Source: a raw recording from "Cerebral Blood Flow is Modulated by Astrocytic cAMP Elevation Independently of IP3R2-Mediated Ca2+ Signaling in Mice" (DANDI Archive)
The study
The authors ask whether raising cAMP in mouse cortical astrocytes changes vessel diameter, and whether this needs calcium release through the IP3 receptor type 2 (IP3R2). bPAC, a bacterial enzyme that makes cAMP under blue light, was expressed in astrocytes by AAV.

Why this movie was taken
It is one of many recordings comparing IP3R2 knockout and wild-type mice; it was not chosen for what it shows and may be uneventful. An awake female knockout, about 16 weeks old, is filmed from above the somatosensory cortex with a one-photon macroscope. Albumin-mScarlet labels plasma, so surface vessels are bright. Left: fluorescence. Right: smoothed change from the first 14 s, -5% (black) to +5% (white), mid-grey none. Bright lines along both walls mean widening, dark lines narrowing, one of each movement. Blue light: 14.2 to 15.2 s; light leak can dim all vessels then. The excerpt runs 0 to 89.4 s, 0.6 s per frame (three raw frames averaged). Small sideways shifts were corrected and broad brightness changes divided out; slow, even brightening can come from background bleaching. Scale not recorded. Astrocytes, cAMP and calcium are not shown.

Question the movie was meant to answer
Does vessel diameter change after the light pulse in a mouse lacking IP3R2 and, if so, in which vessels, in which direction and when?

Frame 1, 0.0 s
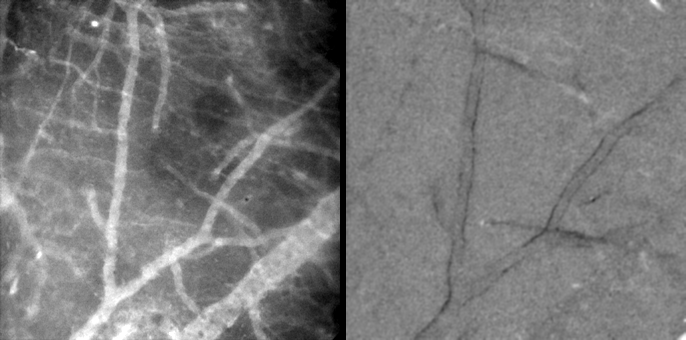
The pial vessels on this awake mouse's cortex carry albumin-mScarlet in their plasma, so each lumen is outlined by labelled blood. A smooth tree, with two long branches meeting a trunk, is probably arterial: its walls move together, as smooth muscle would make them. The very wide, mottled vessel beside it is probably a vein, its texture perhaps from blood cells excluding dye. These identities are inferred from form and behaviour, since no smooth muscle marker is present.

In arteries, smooth muscle sets diameter through its own calcium and cAMP, adjusted by neurons, arousal and the astrocyte endfeet that wrap penetrating and parenchymal vessels. Blue light will drive bPAC to make cAMP inside astrocytes. Because these animals lack IP3R2, the main route for astrocytic calcium release from stores, any response would have to manage largely without it.

The light is still 14 s away, yet the tree is not at rest: paired dark lines along both branches and into the trunk show it slightly narrower than its own pre-light average. A thin crossing vessel is also darker, while the wide vessel shows no clear wall change. This is probably spontaneous tone fluctuation, common in awake mice, and sets the background a light response must exceed.

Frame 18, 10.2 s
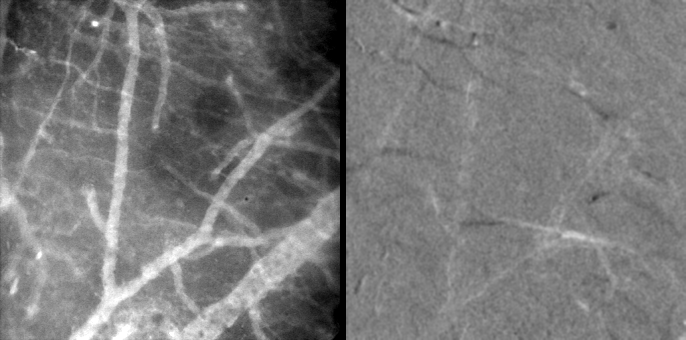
The arterial tree keeps fluctuating around its resting diameter, widening and narrowing about every 3 s, all before the light. Both long branches widen to about 6% above their pre-light mean by 2.4 s and narrow to about 7% below it at 3.6 s, when the lumen darkens along with its walls. A smaller widening follows at 6.0 s and a second narrowing, about 5%, at 7.2 s. They are near baseline at 8.4 s, and at 10.2 s only faintly brighter, without crisp paired wall lines.

Opposite walls move outward and inward together, while fixed bright spots in the tissue stay sharp, so real changes of calibre fit better than focus shifts. These swings are faster than the usual vasomotion of awake mice, 0.05 to 0.25 Hz [PMC12361817], so muscle tone may not act alone: passive stretch by blood pressure, or heartbeat and breathing sampled too coarsely, could contribute.

The thin crossing vessel behaves differently, with dark and bright stretches replacing each other along its length. Red cells and plasma gaps passing through probably cause this, rather than diameter changes. The presumed vein shows no consistent wall movement. A light response must exceed or outlast these swings.

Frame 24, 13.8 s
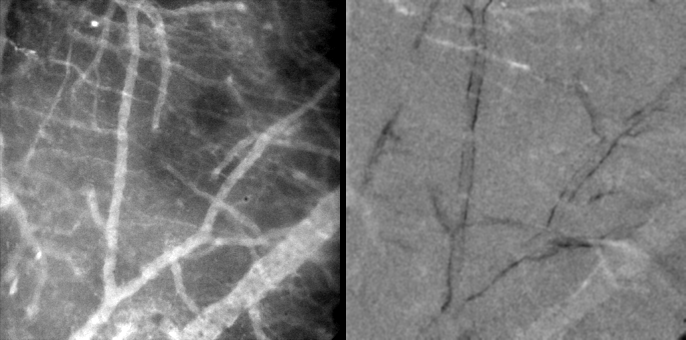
The arterial tree makes its largest widening so far, still before the light, then reverses. Both long branches widen together by 10.8 s, with bright lines along both walls, peak about 7% above their pre-light mean at 11.4 s, and stay about 4% wide through 12.6 s as the lines soften. They are near baseline at 13.2 s, and by 13.8 s paired dark lines show them narrowed by about 5%, along with the side stub and part of the trunk.

The fall from wide to narrow takes about 1.2 s, much like the earlier swing at 2.4 to 3.6 s. Smooth muscle regaining tone could produce it, with a change in blood pressure perhaps adding a passive part; the movie cannot separate these. A thin arteriole-like vessel to the side dims at the same time, while the presumed vein brightens slightly, so the change is not a uniform dimming.

The thin crossing vessel brightens along much of its length at 10.8 s and darkens in part at 13.8 s, so passing red cells may not be its whole story. Because this narrowing precedes the pulse, it cannot be credited to bPAC, and any early post-light change starts from it.

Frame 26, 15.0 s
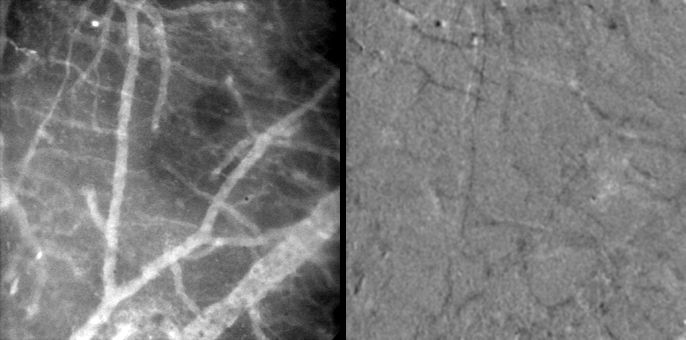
The arterial tree stays narrowed into the start of the light, then loses that narrowing before the pulse ends. At 14.4 s dark lines still follow both walls of the long branches and the trunk, and the lumen of a short side branch darkens. By 15.0 s most of these lines are gone, so the tree is probably near its resting diameter. The upper part of one branch keeps one bright wall and one dark wall, the sign of sideways movement rather than diameter change.

bPAC is probably already making cAMP in the astrocytes, but the narrowing began at about light onset or earlier, and its loss within 0.6 s looks like another of the earlier swings. Body movement, a focus change or light leak could also alter wall contrast here, though vessels do not dim uniformly. The presumed vein's brightening has also faded, so it was transient. No light response can yet be claimed.

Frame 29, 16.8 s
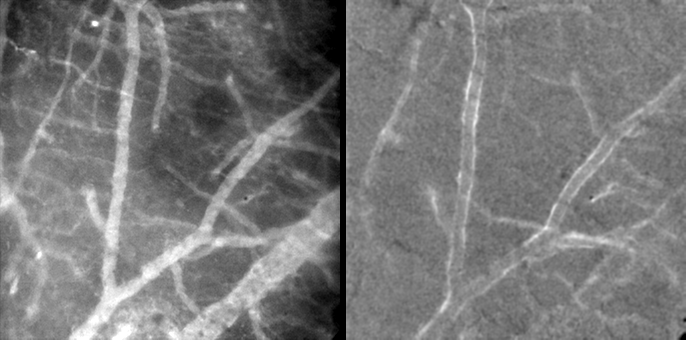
The arterial tree is now dilating, and the widening is already larger than any before the light. At 15.6 s, just after the light ends, bright lines appear along both walls of parts of the two long branches. They strengthen and lengthen through 16.8 s, reaching the trunk, the short stub and the side branches near the fork, by which time the long branches and trunk are about 11% wider than their pre-light mean, against 7% at the largest earlier swing. The thin arteriole-like vessel also brightens along its length, as does a fine vessel that crosses the tree at the fork, consistent with wider or fuller lumens too narrow to show separate walls. The presumed vein shows no clear wall movement, so the response looks arterial.

Paired outward movement over more than a second suggests smooth muscle relaxing. Astrocytic cAMP could cause this through a dilating signal such as potassium, adenosine or prostaglandins, without needing IP3R2. That route is a guess: blue light alone relaxes arteriolar muscle and dilates arterioles but not veins in mice without any opsin [PMC5290324], and arousal by the flash could also fit. The tree also rose steadily from narrow to wide at 0 to 2.4 s, so a steady rise by itself does not mark a light response.

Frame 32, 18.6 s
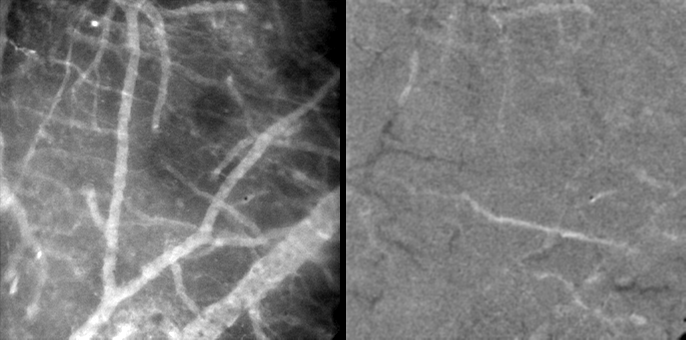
The arterial tree reaches the peak of its post-light dilation and then loses it quickly. Both long branches and the trunk are about 11% wider than their pre-light mean at 17.4 s, keep bright lines along both walls through 18.0 s, and by 18.6 s are back at the pre-light average. Widening therefore lasted about as long as the swing at 10.2 to 12.6 s but was well over half as large again, so the brief duration argues against a sustained response while the size still allows a transient one. Smooth muscle regaining tone, helped perhaps by falling pressure, could close the arteries; fast returns also ended earlier swings. cAMP could still be high in astrocytes, and a slower effect remains possible.

The fine vessel that crosses at the fork stays bright and now forms one continuous line past it into the region of the side branch. Its independence from the arteries suggests altered plasma and red-cell content, or its own calibre change. The thin arteriole-like vessel is mixed, bright above and darker below, and has on average already fallen below its baseline while the main tree is only reaching it. The presumed vein still shows no consistent wall movement.

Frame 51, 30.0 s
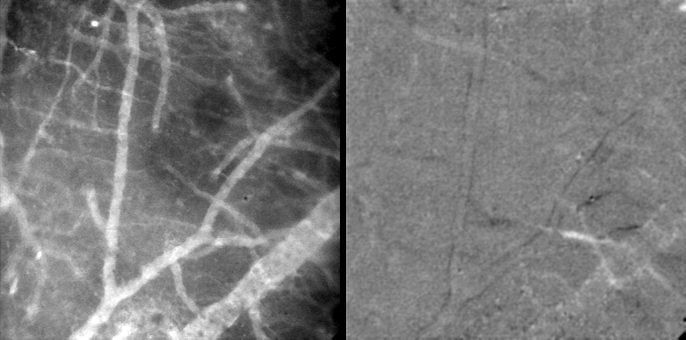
The arterial tree overshoots into narrowing straight after its dilation, then keeps swinging around its resting diameter, with no sustained dilation by 30.0 s, about 15 s after the light. Paired dark lines mark narrowing of about 7 to 8% along both long branches and the trunk at 19.2 to 19.8 s, still present at 20.4 s. After weaker swings the tree widens by about 4% at 24.6 to 25.2 s, then shows the strongest narrowing so far, about 9%, at 26.4 s, also involving the stub. It is back at baseline by 28.2 s, narrows again by about 6% at 29.4 s, and is partly recovered at 30.0 s.

The undershoot could be muscle tone rebounding after the dilation, or simply the next fluctuation. None of the widenings here reaches half the size of the one after the pulse, so that dilation still stands out, although changing arousal or blood pressure could have produced it. A slow cAMP effect is not yet excluded.

The fine crossing vessel carries bright stretches that break up and shift, with a dark gap at 28.2 s, even while the arteries narrow. This supports changing red-cell and plasma content. The presumed vein brightens patchily at times but shows no consistent paired wall movement.

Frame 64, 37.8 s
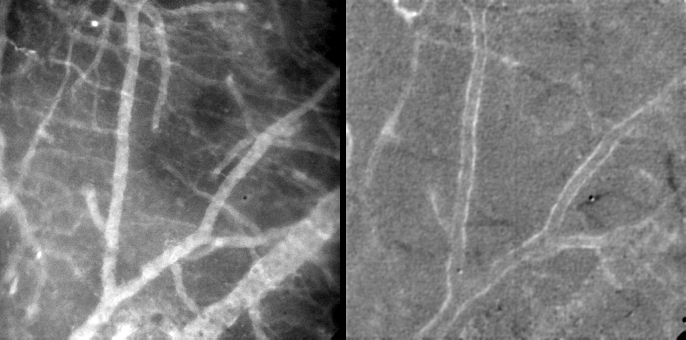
The arterial tree runs through two more cycles and ends this interval strongly dilated, about 23 s after the light. Narrowing at 31.8 s fades through 32.4 s, and the walls brighten unevenly as the tree widens slightly, about 3%, at 33.6 s. Paired dark lines mark narrowing of about 7% along both long branches, the trunk and the side branch at the fork at 34.8 to 35.4 s. The tree is near baseline at 36.6 s, slightly wide at 37.2 s, and by 37.8 s crisp bright lines follow both walls of the long branches and trunk, about 11% wide, almost the peak reached after the pulse. The stub, side branch and thin arteriole-like vessel brighten too.

The presumed vein lacks matching wall lines and the fine crossing vessel is partly dark, so a focus change fits poorly. Smooth muscle relaxing throughout the tree is more likely, perhaps after arousal or movement, or as a delayed cAMP effect. No light precedes it by less than 22 s, so the tree can probably dilate this much spontaneously, which weakens the case that the post-light dilation needed the light.

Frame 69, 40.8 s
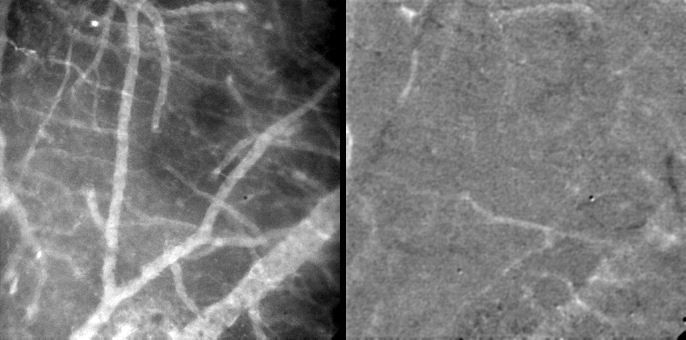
The arterial tree reaches its widest state so far and then closes. From 37.8 s bright lines follow both walls of the long branches and trunk, and they strengthen to about 14% above the pre-light mean at 39.6 s, with paired lines also on the side branch at the fork and brightening of the stub and thin arteriole-like vessel. The tree is still about 10% wide at 40.2 s, and by 40.8 s it is back near baseline.

Tree-wide widening lasting over 2 s fits relaxed smooth muscle. The return is fast, as after the light, so falling blood pressure may add to returning tone, but fixed bright spots in the tissue keep their sharpness and give no support to a focus shift. This dilation, like the one after the pulse, did not persist, which argues against it being the lasting delayed cAMP effect I left open.

The fine crossing vessel darkens in part early on, brightens from 39.6 s and is clearest at 40.8 s, when the arteries are at rest. Its plasma content or calibre therefore changes on its own schedule. The presumed vein shows no clear paired wall movement.

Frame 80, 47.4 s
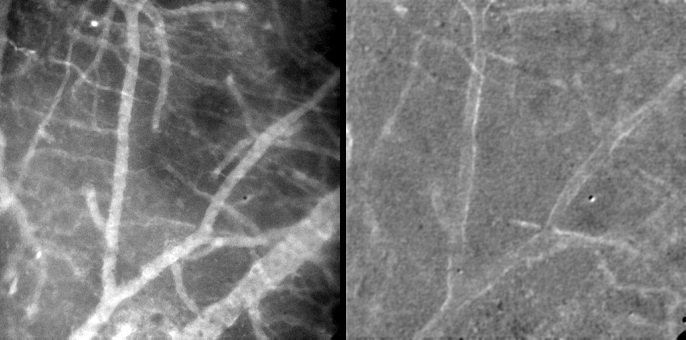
The arterial tree keeps alternating around its resting diameter and ends modestly dilated, about 32 s after the light. The return to baseline at 40.8 s overshoots: at 41.4 to 42.0 s paired dark lines mark narrowing of about 6% along both long branches, the side branch at the fork and, weakly, the trunk. A slight widening of about 3% follows at 43.8 s and a faint narrowing at 45.0 s, and by 47.4 s bright lines follow both walls of the branches and trunk, about 6% wide. One wall of the longer upright branch is much brighter than the other, but both brighten and the same wall leads in most swings, so uneven wall movement or contrast explains this better than sideways movement. Smooth muscle tone or pressure fluctuations explain the cycles better than a lasting cAMP effect.

The fine crossing vessel is brightest just past the fork at 44.4 s and stays bright there through both arterial narrowing and widening. A second fine vessel lights up briefly at 46.2 to 46.8 s. Both changes probably reflect plasma replacing red cells, independent of arterial tone. The presumed vein shows no clear paired wall movement.

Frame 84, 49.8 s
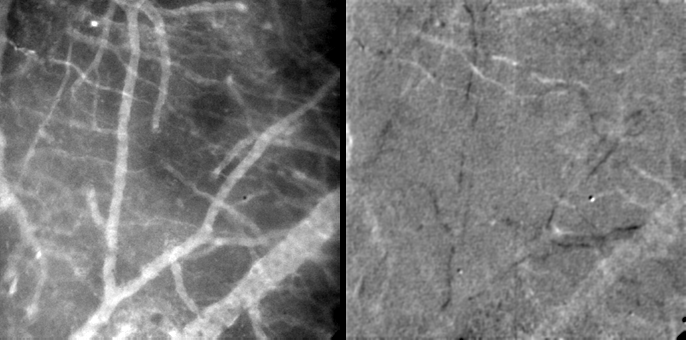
The arterial tree widens further to about 8% above its pre-light mean at 48.6 s, then reverses into narrowing about 35 s after the light. Bright lines follow both walls of the long branches and trunk through 48.6 s, when the side branch at the fork is also widened. The lines fade almost everywhere by 49.2 s, and by 49.8 s dark lines mark narrowing, strongest and clearly paired on the side branch but broken along the long branches. The thin arteriole-like vessel darkens too. Falling through baseline over about 1.2 s fits returning smooth muscle tone, perhaps helped by falling pressure. Another reversal argues against a lasting cAMP effect.

The presumed vein brightens diffusely as the arteries narrow, without paired wall lines, so its plasma content may have changed. Several fine vessels near the upright branch also brighten. The fine crossing vessel fades by 48.6 s, probably as red cells replace plasma.

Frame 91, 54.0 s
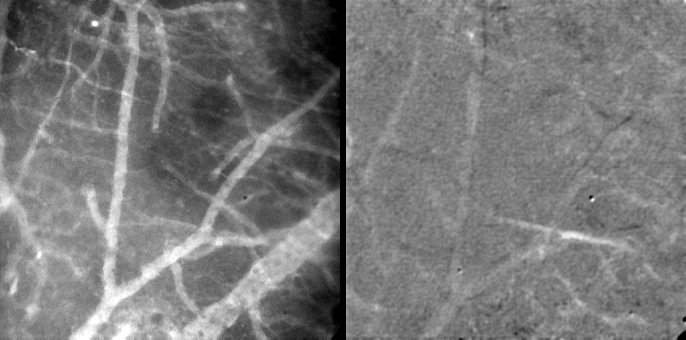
The arterial tree goes through two more narrow-and-recover cycles and is back near its resting diameter by 54.0 s, about 39 s after the light, so it still shows no lasting response. Paired dark lines mark narrowing of both long branches, the trunk and the side branch at 50.4 s. They largely fade by 51.0 s, return crisply by 52.8 s, persist on the long branches at 53.4 s, then mostly disappear. The remaining faint lumen brightening lacks paired walls, so it is not clear widening.

The presumed vein brightens diffusely at 49.8 to 50.4 s and again at 52.8 s, both times while the arteries narrow, and fades in between. This coupling suggests a shared cause, perhaps pressure or a focus shift from brain movement, alongside smooth muscle tone.

The fine crossing vessel lights up on the side-branch side of the fork at 53.4 s, then on both sides by 54.0 s. Labelled plasma probably replaced red cells there, since the arteries were returning to baseline, although its own widening is possible.

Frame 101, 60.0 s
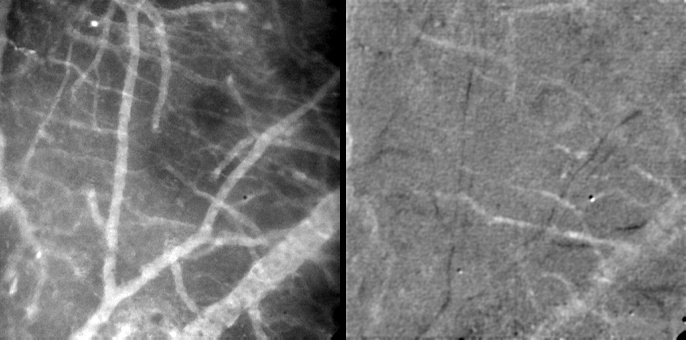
The arterial tree runs through two more widen-and-narrow cycles and is narrowed at 60.0 s, 45 s after the light ended, so it still holds no lasting diameter change. Both long branches and the trunk widen from 55.2 s, most clearly at 55.8 s, about 6%, then show crisp paired dark lines, about 7% narrow, by 57.0 s. They are near baseline at 58.2 s. The widening at 58.8 s is slightly smaller, about 5%, and shows best along one wall of the upright branch, and the narrowing at 60.0 s is patchier.

The presumed vein brightens diffusely at 57.0 and 60.0 s, again as the arteries narrow and about 1.2 s after each widening, and fades between. A wave of blood volume reaching the vein after each arterial dilation could explain this delay, as could shared pressure, but neither is measured here.

The fine crossing vessel stays bright beyond the fork through both arterial states, dimming on the other side at 58.2 s. Another fine vessel near the upright branch lights up at 58.2 to 58.8 s. Shifting plasma and red-cell content still explains these best.

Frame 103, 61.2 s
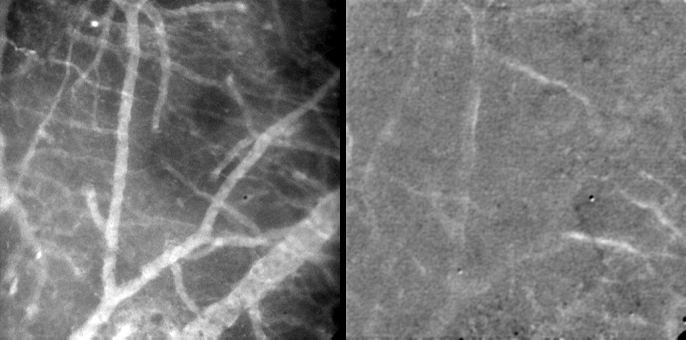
The arterial tree recovers from its patchy narrowing within 1.2 s, leaving no lasting diameter change 46 s after the light. The upright branch's dark lines mostly fade by 60.6 s, while those on the other long branch persist faintly until 61.2 s. The upright branch then brightens, mainly along the wall that also moves most in other swings. The presumed vein's diffuse brightening fades as the arteries recover, as after earlier narrowings.

The fine crossing vessel loses its bright stretch before the fork but stays bright beyond it, on the side toward the presumed vein. Plasma-rich blood probably enters from the end near the vein, so the far part has emptied of plasma first while a new stretch fills behind it; flow direction is uncertain from so few frames. A neighbouring fine vessel lights up at 60.6 s, then fades at its far end while staying bright near the vein. A third fine vessel, between the long branches, also brightens. These changes outlast the arterial narrowing, so blood content still explains them better than arterial tone.

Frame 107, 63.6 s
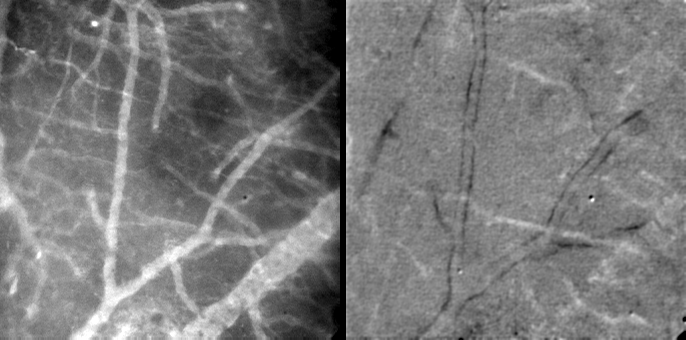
The arterial tree runs through another widen-and-narrow cycle and ends with its deepest narrowing so far, 48 s after the light, still without a lasting shift. At 61.8 to 62.4 s both long branches and the trunk are about 4% wide, showing mostly along one wall of the upright branch. The tree is near baseline at 63.0 s, and by 63.6 s paired dark lines follow both long branches and the trunk, about 9% narrow, with the stub, side branch and thin arteriole-like vessel darkening too. The fall takes about 1.2 s, like the earlier closures, so contracting smooth muscle with falling pressure could produce it. The presumed vein is already diffusely brighter at 62.4 to 63.0 s, before the arteries narrow, so its brightening follows the preceding widening rather than the narrowing itself.

The fine crossing vessel lights up progressively farther from the vein, from beyond the fork at 61.2 s to past the upright branch by 62.4 s, then fades. That order favours plasma travelling away from the vein, although each step takes only one or two frames.

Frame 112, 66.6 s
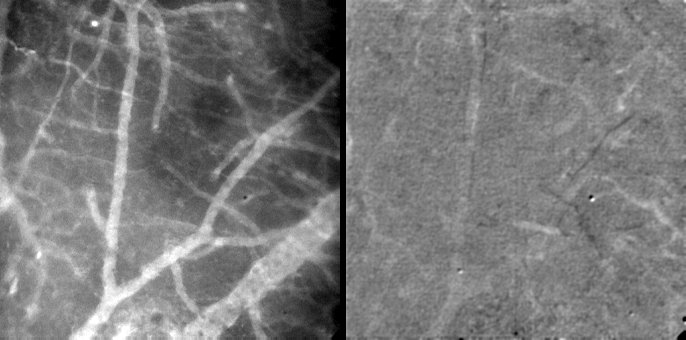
The arterial tree stays mostly narrowed for about 2.4 s, then returns close to its resting diameter by 66.6 s, 51 s after the light, again without a lasting shift. The narrowing eases at 64.8 s, mainly on the upright branch and stub, and returns with crisp paired dark lines on both long branches and the trunk at 65.4 s. By 66.0 s it is easing again, with one wall still dark on the other long branch. A smooth muscle contraction with smaller swings on top could explain this. The thin arteriole-like vessel is near its baseline by 64.8 s, ahead of the tree, which is still about 6% narrow.

The fine crossing vessel's bright stretch sits beyond the fork at 65.4 s, at the fork at 66.0 s and before it at 66.6 s. Together with the retreat from the vein at 63.6 to 64.8 s, this favours plasma travelling away from the vein, though coarse sampling could mislead. Another fine vessel crossing the branch darkens at 64.8 and 66.6 s, probably as red cells fill it.

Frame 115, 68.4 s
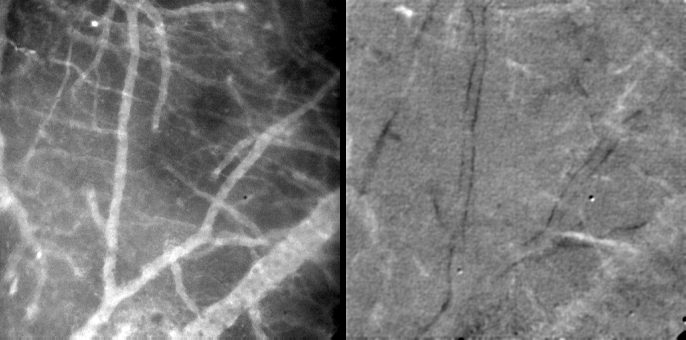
The arterial tree goes through another brief fluctuation and ends clearly narrowed, 53 s after the light, so it still shows no lasting response. Both long branches and the trunk brighten faintly at 67.2 s, about 2% wide and without crisp paired walls, so this widening is marginal, and are at baseline by 67.8 s. By 68.4 s paired dark lines follow both long branches, about 7% narrow, with dark wall lines on the trunk and side branch, and the stub and thin arteriole-like vessel darken too. Contracting smooth muscle could narrow the whole tree, and a fall in blood pressure could speed the onset. The presumed vein brightens diffusely at the same moment, as in several earlier narrowings.

The fine crossing vessel's bright stretch appears near the vein at 67.8 s and reaches back to the fork by 68.4 s. This repeat supports plasma travelling away from the vein, though coarse sampling still limits confidence. The other fine vessel crossing the branch loses its darkening by 67.2 s, consistent with red cells clearing.

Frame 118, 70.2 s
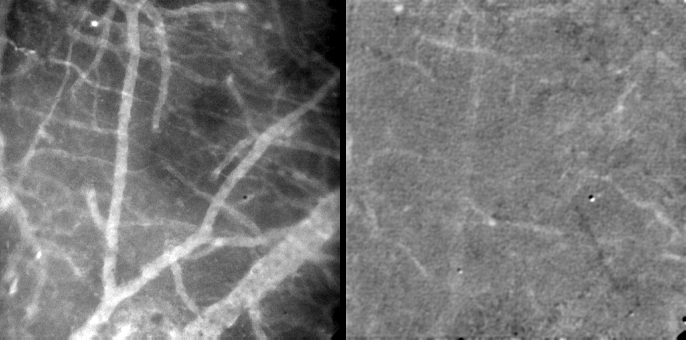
The arterial tree holds its narrowing to 69.0 s, then relaxes to near its resting diameter by 70.2 s, 55 s after the light, again with no lasting shift. Paired dark lines on both long branches thin to faint, broken traces at 69.6 s and then vanish, while the side branch has already recovered. This stepwise recovery over about 1.2 s fits relaxing smooth muscle. The thin arteriole-like vessel recovers first: its darkening is already weaker at 69.0 s, and it is near its resting width at 69.6 s, when the tree is still about 4% narrow. The presumed vein's diffuse brightening fades as the arteries recover, as in earlier cycles.

The fine crossing vessel's bright stretch extends past the fork at 69.0 s, then clears from the end near the vein until it lies before the fork at 70.2 s. A second fine vessel shows a bright stretch moving the same way, from between the long branches across the upright one. Both support plasma-rich stretches travelling away from the vein. A faint dark line lengthens toward the vein, perhaps red cells filling another fine vessel.

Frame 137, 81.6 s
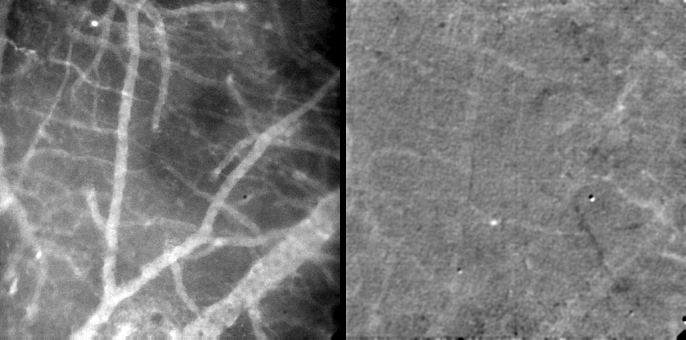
The arterial tree goes through three more clear narrowings separated by returns to about its resting diameter, and is only about 3% narrow at 81.6 s, 66 s after the light, with no lasting shift. At 72.0 s dark lines mark narrowing of about 7% in both long branches, the trunk, stub and side branch, and the thin arteriole-like vessel darkens. By 73.8 s this is gone and the upright branch is slightly wide; an equally strong narrowing follows at 75.0 s and is fading at 75.6 s. A widening of about 3% at 76.8 s, a slight dip at 78.0 s and a third narrowing of about 6% at 80.4 s complete the sequence. Widenings are now smaller than at 37.8 to 48.6 s, so the swings have calmed mainly on the dilating side. Fluctuating smooth muscle tone, with pressure perhaps contributing, still fits best.

The presumed vein brightens diffusely at 72.0, 75.0 and 78.0 s, each about 1.2 s after a small arterial widening.

The fine crossing vessel is dark beyond the fork at 73.8 s, then bright there at 75.6 to 79.8 s, fading by 81.6 s. The fine vessel that darkened toward the vein at 70.2 s is bright at 79.8 s and dark again at 81.6 s. Both probably alternate between red cells and plasma without needing calibre change.

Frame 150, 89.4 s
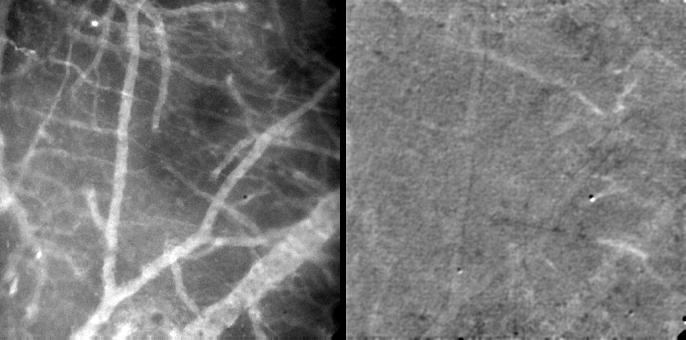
The arterial tree goes through three more modest narrowings and ends about 3% narrow, close to its resting diameter, 74 s after the light. A weak narrowing at 83.4 s gives way to a slight widening, about 3%, at 85.2 s; both long branches then narrow by about 6% with paired dark lines at 86.4 s. This is nearly gone by 87.6 s, but another narrowing of about 6% follows at 88.8 s and is recovering at 89.4 s. Arteries therefore still show brief swings like those before the pulse, with no sustained light response. One recording without a bPAC or cAMP readout cannot show whether IP3R2 loss explains this.

The fine vessel darkening toward the presumed vein appears to reach it at 82.2 to 82.8 s, where a dark streak forms inside the vein, probably red cells draining in. That supports the vein's identity. In the fine crossing vessel, plasma spans the fork at 87.0 s, then a dark gap passes from just beyond the fork to before it by 89.4 s, again favouring flow away from the vein.

